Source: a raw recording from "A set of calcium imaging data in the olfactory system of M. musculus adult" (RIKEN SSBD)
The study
The authors use in vivo two-photon GCaMP imaging at several stages of the adult mouse olfactory system, comparing activity during nasal airflow and during odors at several dilutions.

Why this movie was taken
It is one trial of a concentration series that also includes blank, octylamine and other 'Pna' trials. The mouse is tracheotomized; artificial sniffing is inferred at one cycle per 0.6 s. The odor is 'Pna' (probably phenethylamine) 1:300, inferred from the file label. GCaMP3 reports calcium in mitral/tufted cells (dendrites in glomeruli, inferred; nothing is labelled in the frames). Both panels show the same 509 x 24 µm strip, 0.66 µm per pixel, enlarged 3x. Top: fluorescence in gray, fixed contrast, lightly smoothed. Bottom: dF/F against the mean of 37-42 s, 4 µm blur: black no change, red +30%, yellow +80%, white +150% or more, blue -25%, cyan -50%. There are 377 frames, 0.106 s apart, each the mean of 3 scans, covering 37.0-76.9 s of a 77 s recording. Stimulus times are unknown, so the baseline may not be odor-free. Motion, bleaching and detector offset are uncorrected.

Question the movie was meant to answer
Does fluorescence change along the strip during this trial, where and when, and is any change tied to the sniff cycle?

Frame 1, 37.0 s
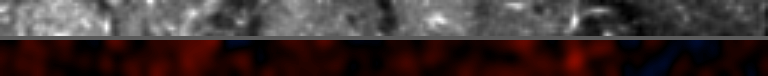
The strip probably crosses several neighbouring glomeruli on the olfactory bulb, where sensory axons expressing the same odorant receptor release glutamate onto the apical dendrite tufts of mitral and tufted cells. Depolarised tufts admit calcium through voltage-gated channels and NMDA receptors, and GCaMP3 brightens as it binds that calcium, while periglomerular and short-axon cells restrain the input. The patches of bright, textured neuropil, tens of micrometres across, fit dendritic tufts; the dark gaps between them are probably vessels or unlabelled cell bodies around glomeruli, and the dimmer far end holds less indicator or lies out of focus.

In other work, each inhalation delivers odor, and even plain airflow, to the receptors, so tuft calcium can rise and fall with the sniff. Because this mouse is tracheotomized, nasal airflow is set separately from its breathing. The trial asks which glomeruli the odor, probably phenethylamine, recruits at 1:300, and whether they follow the 0.6 s cycle.

For now the tufts sit within a few percent of their 37-42 s average, which may itself include airflow drive and so need not be true rest: dF/F is weakly positive and patchy over much of the strip, near zero toward the dim end, and no glomerulus stands out as a whole. That faint excess could be sniff-driven activity, slow bleaching or noise; one frame cannot separate them.

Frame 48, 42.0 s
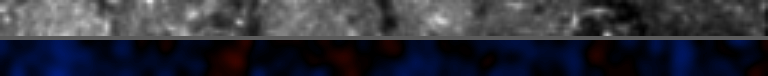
The mitral/tufted tufts are following the artificial sniff, without a lasting response. Between 37 and 42 s calcium rises and falls once every 0.60 s in every glomerulus along the strip: by about 11% from trough to crest in the bright-end glomerulus, 8% in its neighbour, 5% beyond the second dark gap, and only 2-3% in the central territory between the two gaps. The weak excess at 37.0 s is close to a crest and the deficit at 42.0 s is a trough of the same rhythm, so bleaching does not explain that reversal. Plain airflow probably makes receptor axons release glutamate at each inhalation, and calcium falls between sniffs; in other work, artificial sniffing drives axons in about half of all glomeruli and mitral dendrites in about 80% (PMC13116878).

At about 41.1 s one sniff gives an unusually large crest in the neighbour of the bright-end glomerulus, which rises as a unit by about 10% while the bright-end and central glomeruli stay near baseline; it is back near baseline by 42.0 s. Tufts in one glomerulus share sensory input, so it was probably more strongly driven for that sniff. Nothing yet marks odor arrival.

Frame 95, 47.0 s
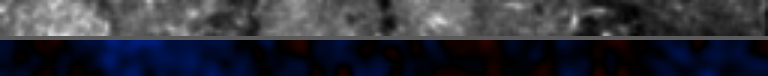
The tufts keep pace with the airflow, and there is still no sustained odor response. The bright-end glomerulus swings by about 10% every 0.6 s: near +5% at 42.8 s, -7% at 44.4 s, +4% at 45.3 s and -6% at 46.1 s, each a crest or trough of an unbroken series of sniffs. Receptor axons probably release glutamate at each inhalation and calcium is then cleared.

The glomeruli do not move quite in step. The bright-end glomerulus crests first, its neighbour about 0.05 s later, the tufts beyond the second gap about 0.08 s later, and the weakly driven central glomerulus last, about 0.12 s later. This is why at 43.7 and 46.1 s the bright-end glomerulus is already below baseline while tufts beyond the second gap are still above it. A fixed order argues against one shared brightness artifact and fits receptors, or tuft circuits, that respond to airflow with different latencies. By 47.0 s the strip is near baseline, apart from a weak deficit mainly in the neighbour.

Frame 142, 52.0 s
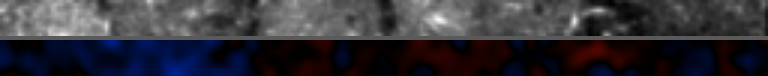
The tufts are still driven by plain airflow, weakly and sniff by sniff, with no sustained odor response. Tufts beyond the second gap swing by about 6% every 0.6 s, near +3 to +4% at 47.8, 49.5 and 52.0 s and about -1% at 48.7 and 51.1 s. The bright-end glomerulus is about 8% low at 48.7 s and 6% low at 50.3 s, and slightly low at 52.0 s while the others are up, as its earlier crest predicts. The central glomerulus barely takes part, swinging by about 2%.

The bright-end glomerulus and its neighbour also drift down by about 3-5% in their average level. Slow bleaching, adaptation to repeated airflow or local inhibition by periglomerular cells could each do this; the neighbour still nearly reaches baseline at some crests, which argues against a complete block of its input. A bright process beside the far dark gap swings by about 8% on the same rhythm. Sideways tissue motion at the sniff is too small, about 0.1 µm, to be the likely cause, though small depth motion cannot be excluded.

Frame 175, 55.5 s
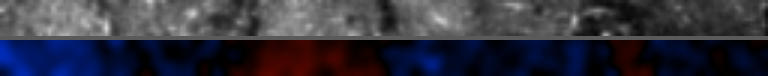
The glomeruli have just left their common airflow rhythm, the first sign that the stimulus is changing. Sniff-timed swings continue regularly to about 55.0 s. The next crest, due near 55.5 s, then fails in the bright-end glomerulus, which stays about 11% low, and the tufts beyond the second gap fall from about +4% to -5%. Over the same moments the central territory between the two dark gaps rises from about -2% to +6%, a small change but larger than any of its earlier airflow swings.

This is probably the start of the odor: receptor axons begin to excite one glomerulus while its neighbours lose drive or are held down by interneurons. Opposite signs argue against a shared brightness change. The airflow itself may also be disturbed as the valve switches, because in the blank trial the tufts beyond the second gap dip at this time too; that would explain the missed crest without any odor. The central rise has no such match in the blank, but it is still too small to be sure of.

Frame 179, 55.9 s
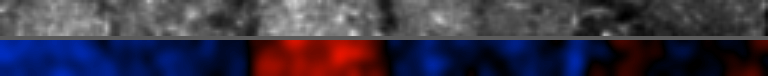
The mitral/tufted tufts between the two dark gaps have just received a strong, nearly synchronous excitation. Their modest excess of about 4-6% holds through 55.8 s, then jumps within about 0.1 s to about 18%, locally 30%, with small bright dendritic processes standing out. The rise fills the territory, about 77 µm wide, and stops at both gaps, as expected if one glomerulus's receptor axons released glutamate together and its tufts admitted calcium; a typical adult mouse glomerulus is about 78 µm across (PMC12686850).

This is a strong candidate for the first effective odor sniff, although less than one cycle cannot show locking or persistence. A focus shift is less likely, because the dendrites keep their positions and neighbours do not brighten.

The bright-end glomerulus was already about 11-15% low before the jump, and the tufts beyond the second gap about 5-7% low, so inhibition triggered by this burst cannot have started their deficits. Reduced input or earlier inhibition could; the nearer neighbour sinks from about -1% to -7%, starting before the jump.

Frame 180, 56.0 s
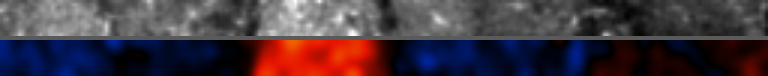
The mitral/tufted tufts of the central glomerulus are still loading with calcium. In about 0.1 s the territory between the two dark gaps climbs from about 18% to 31%, with a patch near 50%, more than ten times its usual airflow swing, which strengthens the case for odor onset. Receptor axons are probably still releasing glutamate and keeping calcium channels open, although GCaMP3's slow rise could also stretch out a shorter burst.

Almost the whole territory gains, and its fine dendrites brighten in place, so shared input fits better than a focus shift or a single active cell. The bright-end glomerulus and its neighbour each recover by about 5%, probably the rise of the same sniff. The tufts beyond the second gap stay about 7% low and do not join in, but their deficit does not deepen either. Lateral inhibition driven by this burst is therefore not visible yet. The faint gain toward the dim end is within the usual flicker, and sniff locking of the odor response remains untested.

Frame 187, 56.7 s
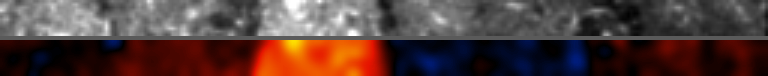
The central glomerulus has partly cleared its first calcium load and taken on a second, larger one, as expected from repeated odor sniffs. Its tufts fall from about 31% to 19% by 56.3 s, jump from 26% to 43% within one frame, and peak near 50% at 56.6 s, with a dendritic patch near 80%. They ease slightly by 56.7 s.

The two bursts peak about 0.6 s apart, one sniff cycle, and the bright-end glomerulus swings with them: about -4% at 56.1 s, -10% at 56.3 s and +2% at 56.7 s. Its neighbour follows, reaching about +9%. The odor response therefore appears to ride on the same sniff that drove the airflow responses. The second burst starts before calcium has cleared, so loads summate; stronger odor delivery could add to this. The fall between the peaks suggests glutamate release is brief at each sniff.

The nearer glomeruli rise with the central one, which argues against strong lateral inhibition there. Across the other gap the tufts differ: they stay about 4-7% low and have almost lost their sniff swing.

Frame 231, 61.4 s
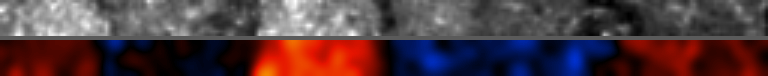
The central glomerulus takes in a burst of calcium at every odor sniff, on top of a load it never fully clears. From 56.0 to 60.8 s its tufts give nine bursts 0.60 s apart. The crests grow from about 31% to 66-68% by 57.8-58.4 s and then hold, while the lows between them rise to about 35-40%, so glutamate release at each sniff outpaces clearance until the two balance. There is no gradual decline: 60.8 s still reaches 66%. The burst due near 61.4 s is only a shoulder at about 32%, probably because odor drive is ending.

These odor bursts crest about 0.09 s before the bright-end glomerulus, whereas under plain airflow the central glomerulus crested 0.12 s after it. Stronger odor drive probably brings its tufts to threshold sooner. Dim-end tufts rise more weakly and slowly, to about 17% at 59.1 s, with small sniff swings.

Tufts beyond the second gap stay 5-9% low and their swing shrinks from about 6% to 1%, while the bright-end glomerulus keeps a 9% swing. In the blank trial they dip by about 5% but keep most of their swing, so altered airflow explains part of the dip, and the odor probably silences the rest through lateral inhibition or reduced receptor drive. The nearer neighbour is also lowered, but still swings.

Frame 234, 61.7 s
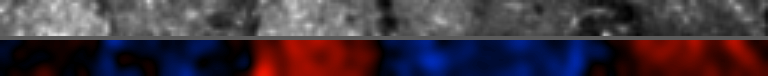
The central glomerulus is clearing much of its calcium load after a last, weak burst. Its tufts fall at every step, from about 32% to 16% in 0.3 s, while fine dendrites dim in place; the edge nearest the neighbour stays slightly higher. Pumps and exchangers remove calcium, and because GCaMP3 unbinds it slowly, the true fall is probably faster. A low between odor sniffs would so far have bottomed out near 35-40%, so this fall already goes well below the usual trough, and odor drive is probably waning.

The bright-end glomerulus does not share the loss: it crests at about 13% at 61.5 s, its largest sniff response of the trial, and is back near baseline at 61.7 s. Its neighbour peaks with it at about +2% and the dim-end tufts at about 15%. A sniff therefore still reaches the nose, perhaps with a stronger flow as the odor valve switches. A release from inhibition could add to the large crest. The tufts across the other gap stay about 9% low without a swing, so whatever suppresses them has not yet ended.

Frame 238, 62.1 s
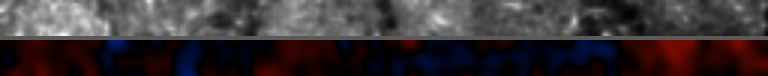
The central glomerulus has nearly emptied its calcium load, so its odor drive has probably ended or become very weak. Its tufts fall from about 16% to 2-5%, with dendrites dimming in place. Together with the drop from 32% at 61.4 s, this is a roughly exponential decline with a time constant near 0.4 s, as expected when calcium extrusion and GCaMP3 unbinding proceed with little new glutamate release. The next sniff reaches the bright-end glomerulus, which crests near +4% at 62.0-62.1 s, but it raises no burst in the central one. Odor offset fits best, though strong adaptation is possible.

At the same sniff the tufts across the second gap recover abruptly, from about 9% below baseline to 1% below within 0.3 s, after more than 6 s without a clear swing. Their suppression therefore lifts as the central response ends. Release from lateral inhibition, odor leaving their own receptors, or restored airflow could each explain this. The neighbour also returns to about baseline. The dim-end tufts stay raised at about 7-8%, so their drive or calcium clearance differs.

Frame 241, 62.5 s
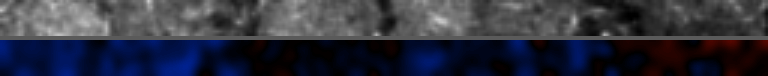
The central glomerulus has returned its tufts to about baseline, completing the decline from its odor response. Its remaining excess of 2-3% is gone by 62.4 s, and no new burst appears, although the other glomeruli have just responded to a sniff. This strengthens the case for odor offset, though adaptation could still silence the glomerulus. The dim-end tufts also decline, from about 7% to 2%, so they probably lost the same odor drive but cleared more slowly.

The bright-end glomerulus falls from about +4% to -7% and its neighbour from about 0 to -7%, the normal trough between two sniffs, coming about 0.6 s after the previous one. The tufts across the second gap fall with them, from about -1% to -5%, so their airflow rhythm is back. Calcium is being cleared between airflow-driven glutamate pulses; because the central glomerulus is quiet, inhibition from it is not needed to explain these falls.

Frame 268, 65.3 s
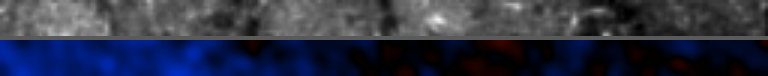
The odor response is over and the strip is back under plain airflow, except for the central glomerulus. Its tufts hold about 3-5% below baseline with no burst, and even their small airflow swing has almost vanished, below 0.5% against 2-3% before the odor. In the blank trial this swing persists, so odor adaptation of the receptors or lasting local inhibition probably silences the glomerulus.

Tufts across the second gap have recovered: they again swing by 4-5% every 0.6 s, between about -5% and +3%. Uniform bleaching therefore cannot explain the lower level elsewhere. The bright-end glomerulus still follows each sniff, but from a level about 8-11% below baseline and with a swing of 6-7% instead of 10%; its low at 65.3 s is a trough, with a crest near -4% just before. The blank trial keeps the larger swing, so this weakening probably follows the odor too. Its neighbour behaves similarly.

The dim-end tufts reach about 6% at sniff crests near 62.7 and 63.3 s, then fade to about -2% by 65.3 s. Slow calcium clearance with some residual odor or airflow drive fits this.

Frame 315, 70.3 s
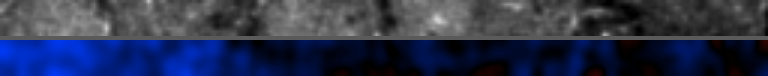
Plain airflow keeps driving the tufts, sniff by sniff, until it appears to fail at the very end of this stretch. The bright-end glomerulus swings by 6-7% every 0.6 s around a level about 11% below baseline: 66.2 and 68.6 s are crests or close to them, while 67.8 and 69.5 s fall near troughs. Its neighbour swings by about 4% around a level 10% low. The tufts beyond the second gap swing by about 5% around baseline, so their input has fully recovered from its earlier suppression. Receptor axons probably release a pulse of glutamate at each inhalation, as before the odor.

After a crest near -7% at 69.9 s, the bright-end glomerulus falls straight past its usual trough to about 19% below baseline at 70.3 s, while its neighbour reaches -13% and the tufts beyond the second gap turn downward too. So large a fall in 0.4 s is too fast for bleaching, and its spread over several glomeruli suggests a shared loss of airflow input.

The central glomerulus stays about 4% below baseline with no burst and almost no swing, which still favours odor offset with lasting adaptation or inhibition.

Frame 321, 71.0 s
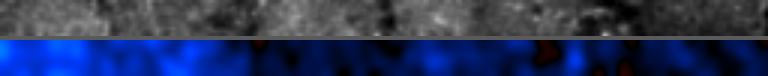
The tufts have lost their airflow rhythm, and calcium is settling to a lower level in nearly every glomerulus. The bright-end glomerulus relaxes smoothly from about 19% to 24% below baseline, without the sniff crest due near 70.5 s. Its neighbour reaches about 15-17% below, the tufts beyond the second gap drop from -4% to -11%, and the bright process beside the far dark gap from -8% to -17%. The fall, with a time constant near 0.4 s, is as fast as the central glomerulus's clearance after the odor, as expected if glutamate release stops and calcium is pumped out.

The artificial sniff has therefore probably been switched off. The blank trial shows the same step at the same time, so the odor is not its cause, and a focus drift or uneven bleaching would hardly repeat on schedule. The glomeruli most strongly driven by airflow lose most, which means that part of their baseline signal was airflow-driven calcium.

The central glomerulus, which had no airflow swing left, hardly changes and stays about 3-5% below baseline.

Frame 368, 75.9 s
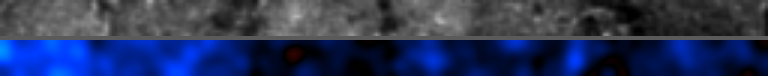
The mitral/tufted tufts have settled into a quiet, steady state. The bright-end glomerulus holds at about 25% below baseline, locally near 30%, for almost 5 s; its neighbour stays about 15-16% low, the tufts beyond the second gap about 10% low and the dim-end tufts about 7% low. The 0.6 s rhythm is absent everywhere: levels wander by only about 1%, where sniff swings of 4-10% would stand out. Airflow-driven glutamate release has therefore probably stopped. Because the 37-42 s reference includes airflow drive, these deficits are better read as calcium without airflow than as active suppression; in the bright-end glomerulus and its neighbour, slow bleaching or drift may add a part, since both were already declining before.

The tufts beyond the second gap now sit close to the level they held during the odor, about 7-9% below baseline, so the odor had removed most of their airflow-driven calcium.

The central glomerulus stays about 3-5% below baseline without another burst, so its odor response is over within this trial.

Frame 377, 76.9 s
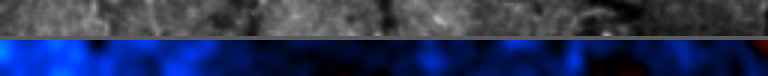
The mitral/tufted tufts stay quiet to the end of the trial. Over about 1 s, more than one sniff cycle, the bright-end glomerulus holds about 24% below baseline and its neighbour about 15% below, with no rise and fall in either. This supports stopped airflow-driven glutamate release. The central glomerulus stays slightly below baseline; one small dendritic spot flickers weakly above it without spreading through the tuft, so it is not a new burst.

Over the whole trial, tuft calcium followed the 0.6 s sniff in all glomeruli until about 70 s, weakly under plain airflow. One central glomerulus added a strong calcium response from about 55.4 to 62.3 s, probably to the odor, in bursts locked to successive sniffs; dim-end tufts gave a weaker one. Tufts beyond the second gap lost their airflow swing during the odor and regained it as the odor response ended. When the rhythm stopped near 70 s, most tufts fell to a lower, steady level.

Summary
In an olfactory bulb glomerulus, receptor axons release glutamate onto mitral/tufted dendrites, calcium enters, and GCaMP3 brightens. Pumps and exchangers then clear the calcium, while local interneurons can restrain the input. From 37 to 55 s the tufts rose and fell with every artificial sniff, by about 10% in the bright-end glomerulus, 5-6% beyond the second gap and 2-3% in the central glomerulus, probably driven by plain airflow.

The territory between the two dark gaps, probably one glomerulus, then responded as a unit. It rose slightly at 55.4 s and gave nine bursts, one per sniff, from 56.0 to 60.8 s. The crests grew from about 31% to 66-68% and held, with lows of 35-40% between them. After a weak last burst at 61.4 s it cleared to baseline by about 62.3 s. Dim-end tufts rose by up to about 17%. Tufts beyond the second gap fell by about 8% and lost their sniff swing during the odor, then regained it at 62.1 s.

From about 70 s the rhythm stopped everywhere and most tufts fell within 1 s to a steady lower level, 25% below baseline in the bright-end glomerulus, probably because the airflow was switched off.

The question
Yes: fluorescence changes, and the changes are tied to the sniff cycle. The central glomerulus responds from about 55.4 to 62.3 s and dim-end tufts more weakly (frames at 55.9, 56.7 and 61.4 s), while tufts beyond the second gap are suppressed. A blank trial of the same strip lacks the central rise, and 1:100 and 1:8100 trials of the same odor repeat it, so an odor response is well supported, although stimulus times are still inferred.

The sniff link is clear. Before the odor every glomerulus has a 0.60 s period, and the nine central bursts recur at 0.60 s. The rhythm disappears near 70 s, in this trial and in the blank. Sideways motion is below about 0.5 µm, and one glomerulus keeps its swing while another loses it, so shared motion is an unlikely cause.

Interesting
1. Tufts beyond the second gap lose most of their airflow swing during the odor, from about 6% to 1%, and fall close to their level without airflow. The blank also dips but keeps about three quarters of its swing, and more of the swing is lost at higher concentration across the three 'Pna' trials. Confidence that the odor suppresses airflow drive is fairly high. The cause is open: lateral inhibition, which can scale with excitation (PMC11908152), or direct inhibition of their receptors. Imaging receptor axon terminals, then silencing short-axon or periglomerular cells, would separate these.

2. The central glomerulus crests last under airflow, about 0.12 s after the bright-end glomerulus, but about 0.09 s before it during the odor. The same advance appears at 1:100 and 1:8100. Stronger drive may bring tufts to threshold sooner; confidence is moderate, because GCaMP3 is slow and large and small signals can differ in shape. A faster indicator and recorded nasal pressure would test it.

3. After the odor the central glomerulus loses its small airflow swing and the bright-end swing drops from about 10% to 6%, unlike in the blank. Receptor adaptation or lasting inhibition is possible, with moderate confidence in the effect and low confidence in its cause. Varying odor duration and the delay before the airflow test, with terminal imaging, would help.

